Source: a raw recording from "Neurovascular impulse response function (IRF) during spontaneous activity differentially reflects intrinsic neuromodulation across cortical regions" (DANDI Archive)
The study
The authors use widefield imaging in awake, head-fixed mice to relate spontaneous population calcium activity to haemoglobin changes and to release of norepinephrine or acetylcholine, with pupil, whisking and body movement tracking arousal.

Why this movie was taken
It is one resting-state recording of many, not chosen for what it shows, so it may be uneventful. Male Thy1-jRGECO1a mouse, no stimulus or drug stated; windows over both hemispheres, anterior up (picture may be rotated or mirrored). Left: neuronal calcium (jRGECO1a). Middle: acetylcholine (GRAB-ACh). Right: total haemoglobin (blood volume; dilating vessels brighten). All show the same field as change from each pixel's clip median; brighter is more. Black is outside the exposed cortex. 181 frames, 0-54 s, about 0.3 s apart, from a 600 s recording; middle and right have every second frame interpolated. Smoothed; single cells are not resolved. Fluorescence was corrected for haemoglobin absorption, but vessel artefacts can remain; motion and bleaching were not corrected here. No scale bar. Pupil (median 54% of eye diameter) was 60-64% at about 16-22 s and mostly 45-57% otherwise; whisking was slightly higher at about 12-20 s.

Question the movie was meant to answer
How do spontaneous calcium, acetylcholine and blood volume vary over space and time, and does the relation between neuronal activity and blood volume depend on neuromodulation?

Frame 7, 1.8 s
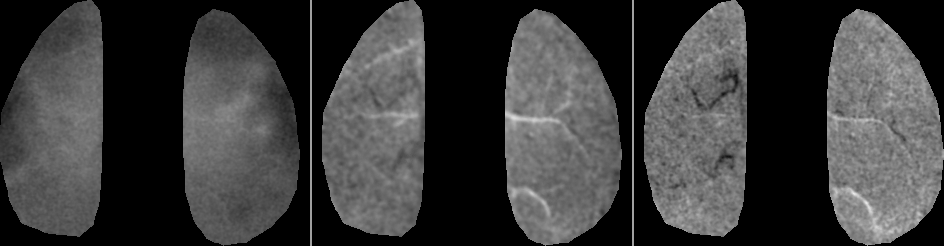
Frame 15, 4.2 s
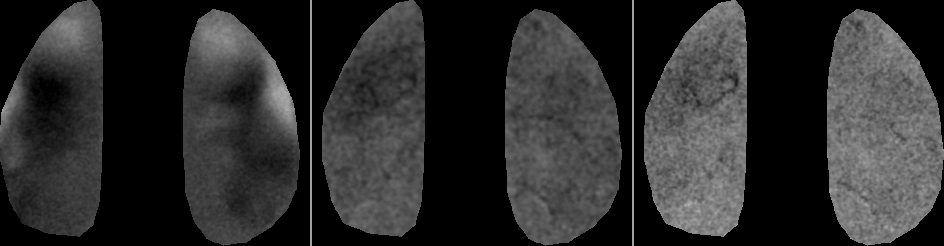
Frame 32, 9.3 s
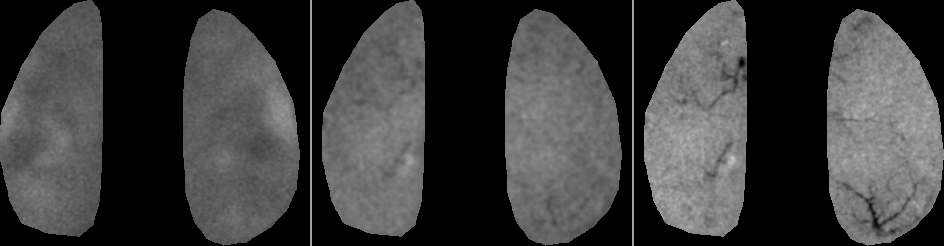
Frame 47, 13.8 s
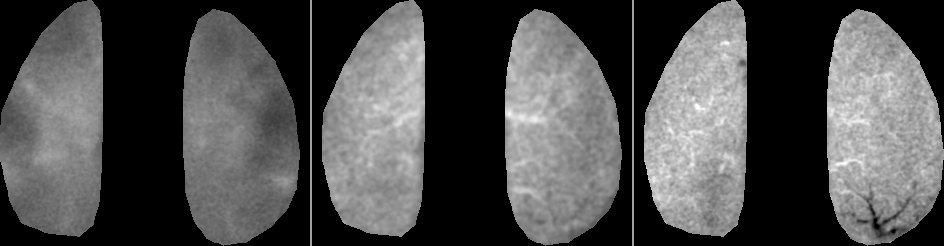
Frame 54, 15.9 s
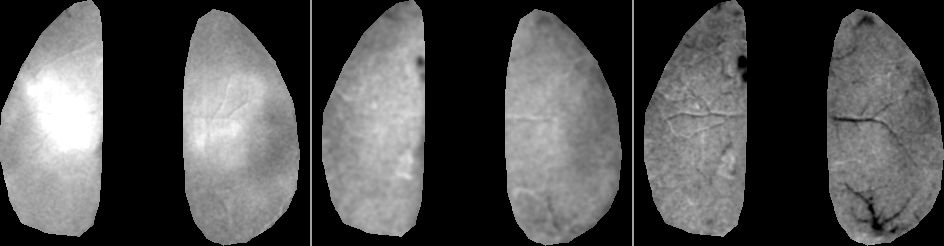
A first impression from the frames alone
Some vessels change in GRAB-ACh with little or no matching change in total haemoglobin, and they brighten and darken with the cortex-wide GRAB-ACh level. Seen: the oblique anterior vessel is bright in GRAB-ACh at 1.5-1.8 s and dark at 12.3, 21.6, 41.4 and 47.7 s, with little trace in blood volume. The transverse vessel is dark in GRAB-ACh at 6.0 and 41.4 s with almost no blood-volume counterpart, and has the opposite sign at 20.7 and 36.6 s. Both tend to be bright when GRAB-ACh is high across cortex (1.8, 10.8 s) and dark when it is low (6.0, 12.3, 47.7 s). Established: oxy- and deoxyhaemoglobin absorb differently, so oxygenation can alter fluorescence while total haemoglobin stays constant. Inference: these are probably draining veins whose oxygenation is imperfectly corrected. Part of the global 'acetylcholine' rhythm may then be oxygenation, or real release may change venous oxygenation in step. This bears directly on the study question and is a sharper explanation than generic residual haemodynamics.

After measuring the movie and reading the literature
Some 'acetylcholine' flicker over veins is probably oxygenation
In one mouse movie, three vein-like vessels brighten and darken in the acetylcholine channel with the whole cortex more closely than blood volume explains, and they do so in the separate red calcium channel too, so blood oxygen altering the light is more likely than acetylcholine, although oxygen itself could not be measured.

The tests that would settle this, oxy- and deoxyhaemoglobin along the vessels and a mutant sensor, could not be run. What follows supports an optical origin; oxygenation is inferred.

The reader saw vessels that change in the acetylcholine channel with little change in blood volume. In 3 of 3 named segments GRAB contrast follows cortex-wide GRAB (r 0.40-0.53), while their haemoglobin contrast does not (-0.13 to 0.23). Random off-vessel strips reach these values in 2-4% of cases. With haemoglobin as covariate the two transverse segments remain unusual, but the oblique one does not quite (8% of strips) until the same mouse's second session. The mismatch is partial: GRAB and haemoglobin in these vessels still correlate at 0.52-0.73, and opposite signs are a minority.

Away from these vessels GRAB texture nearly copies the haemoglobin map, down to pixel noise (median r 0.865), as expected when reflectance noise enters through the correction. The named vessels stand out because the copy weakens there and something else is added.

That addition is shared with the red calcium sensor: r 0.65-0.72, matched by 0 of 150 off-vessel strips. After removing global calcium, GRAB and haemoglobin, pooled vessels show it in 6 of 6 movies, including one with a norepinephrine sensor (0.44-0.84). Unrelated sensors agreeing over blood points to optics rather than transmitter. Pial veins are known to lose deoxyhaemoglobin with minimal volume change during hyperaemia (PMC5003860), and the group's published correction uses fixed pathlengths (PMC11177117). The single-stripe profile argues against sideways motion, but focus change is less well excluded. Timing does not decide: vessel lags are between zero and one 0.6-s sample.

Tracking of the cortex-wide level repeats in 3 of 5 other movies: the same mouse and two of three other acetylcholine mice. It fails in one acetylcholine mouse and in the norepinephrine mouse.

Is the cortex-wide rhythm contaminated? Unknown. In 3 of 6 clips about half the variance of frame-to-frame GRAB change follows haemoglobin with nearly the copy slope; in 3 it does not. The red-channel vein signal predicts global GRAB beyond calcium and haemoglobin in 4 of 6. Release followed by hyperaemia would look the same.

The source paper was not found. The nearest opened paper, PMC12119086, already reports haemodynamic signals in GRAB sensors, including over vessels. What remains is a useful quality-control case: vein contrast shared by two sensors in corrected data.

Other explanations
1. HbT noise copied into GRAB by the correction. Copying is seen in 6 of 6 movies (median local r 0.53-0.87) but the named vessels are where the copy weakens, and it does not enter the calcium channel (0.16). Cortex-wide, fast GRAB follows fast HbT with r2 0.55, 0.47, 0.47 and slope 0.9-1.2, near the copy slope, in 3 of 6 clips; 0.04, 0.04 and 0.13 in the rest, with a negative slope in NE. 8% as the vein explanation.
2. Axial motion or focus: would alter vessel contrast in all optical channels and so predicts green-red covariation too. Not directly tested. Against it, transverse left has calcium-HbT r 0.05 with calcium-GRAB 0.72; for it, calcium-HbT is 0.44 and 0.43 in the other two. Sideways motion is disfavoured by the unipolar profile. 12%.
3. Gain or offset error: predicts scaling with the surge and a multiplied copy of calcium; neither seen. 7%.
4. Real acetylcholine near veins: not needed given the red-channel and GRAB-NE counterpart, but cannot be ruled out as a contribution. 5%.
5. Fluorophore crosstalk: 3-9% in vitro; red vein contrast of 0.2-0.3% is too small to make 0.4-0.8% in green. 3%.

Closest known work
Nearest: PMC12119086 (opened). Same: GRAB sensors including GRAB-ACh3.0 carry haemodynamic signals, vessel and neuropil regions are compared, oxygenation is named as a factor. Differs: the vessel comparison is two-photon, with no simultaneous HbT.
PMC5003860 (opened): veins change HbR with little HbT change; absorption contaminates fluorescence; fixed pathlengths are approximations. Differs: GCaMP and evoked responses in the passages read.
PMC11177117 (opened): same sensor pair and correction; no vein residual or noise-copy analysis found.
PMC13251989 (not opened; title and opening): cortical ACh in arousal, not vessels.
Left as new: only the demonstration, in corrected two-colour data, that vein contrast is shared by green and red sensors beyond HbT and often tracks the cortex-wide GRAB level.

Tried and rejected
- Local GRAB-HbT similarity as biology: rejected, pixel noise matches too. The a check map of it was wrongly scaled (all channels looked saturated) and was remeasured.
- HbT-subtracted residual as a clean oxygenation signal: it approximates undoing the correction, so its strong correlations are not used as proof; conclusions rest on unsubtracted GRAB with HbT as covariate.
- A consistent vein delay: not upheld for each vessel.
- A general link between veins and global GRAB: rejected by 2 of 5 other movies.
- Could processing create it? Median subtraction, cropping and smoothing act alike on vessels and on off-vessel strips, which rarely reach the same values. Interpolated frames were excluded. High-pass filtering makes non-vessel pixels anticorrelate in some movies (-0.48 in 207), so partial values there may be inflated. The authors' correction itself can produce the green vein signal, which is part of the preferred explanation. Clips are 54-s excerpts of 600-s recordings.
- One run failed on panel cropping, redone in a check.

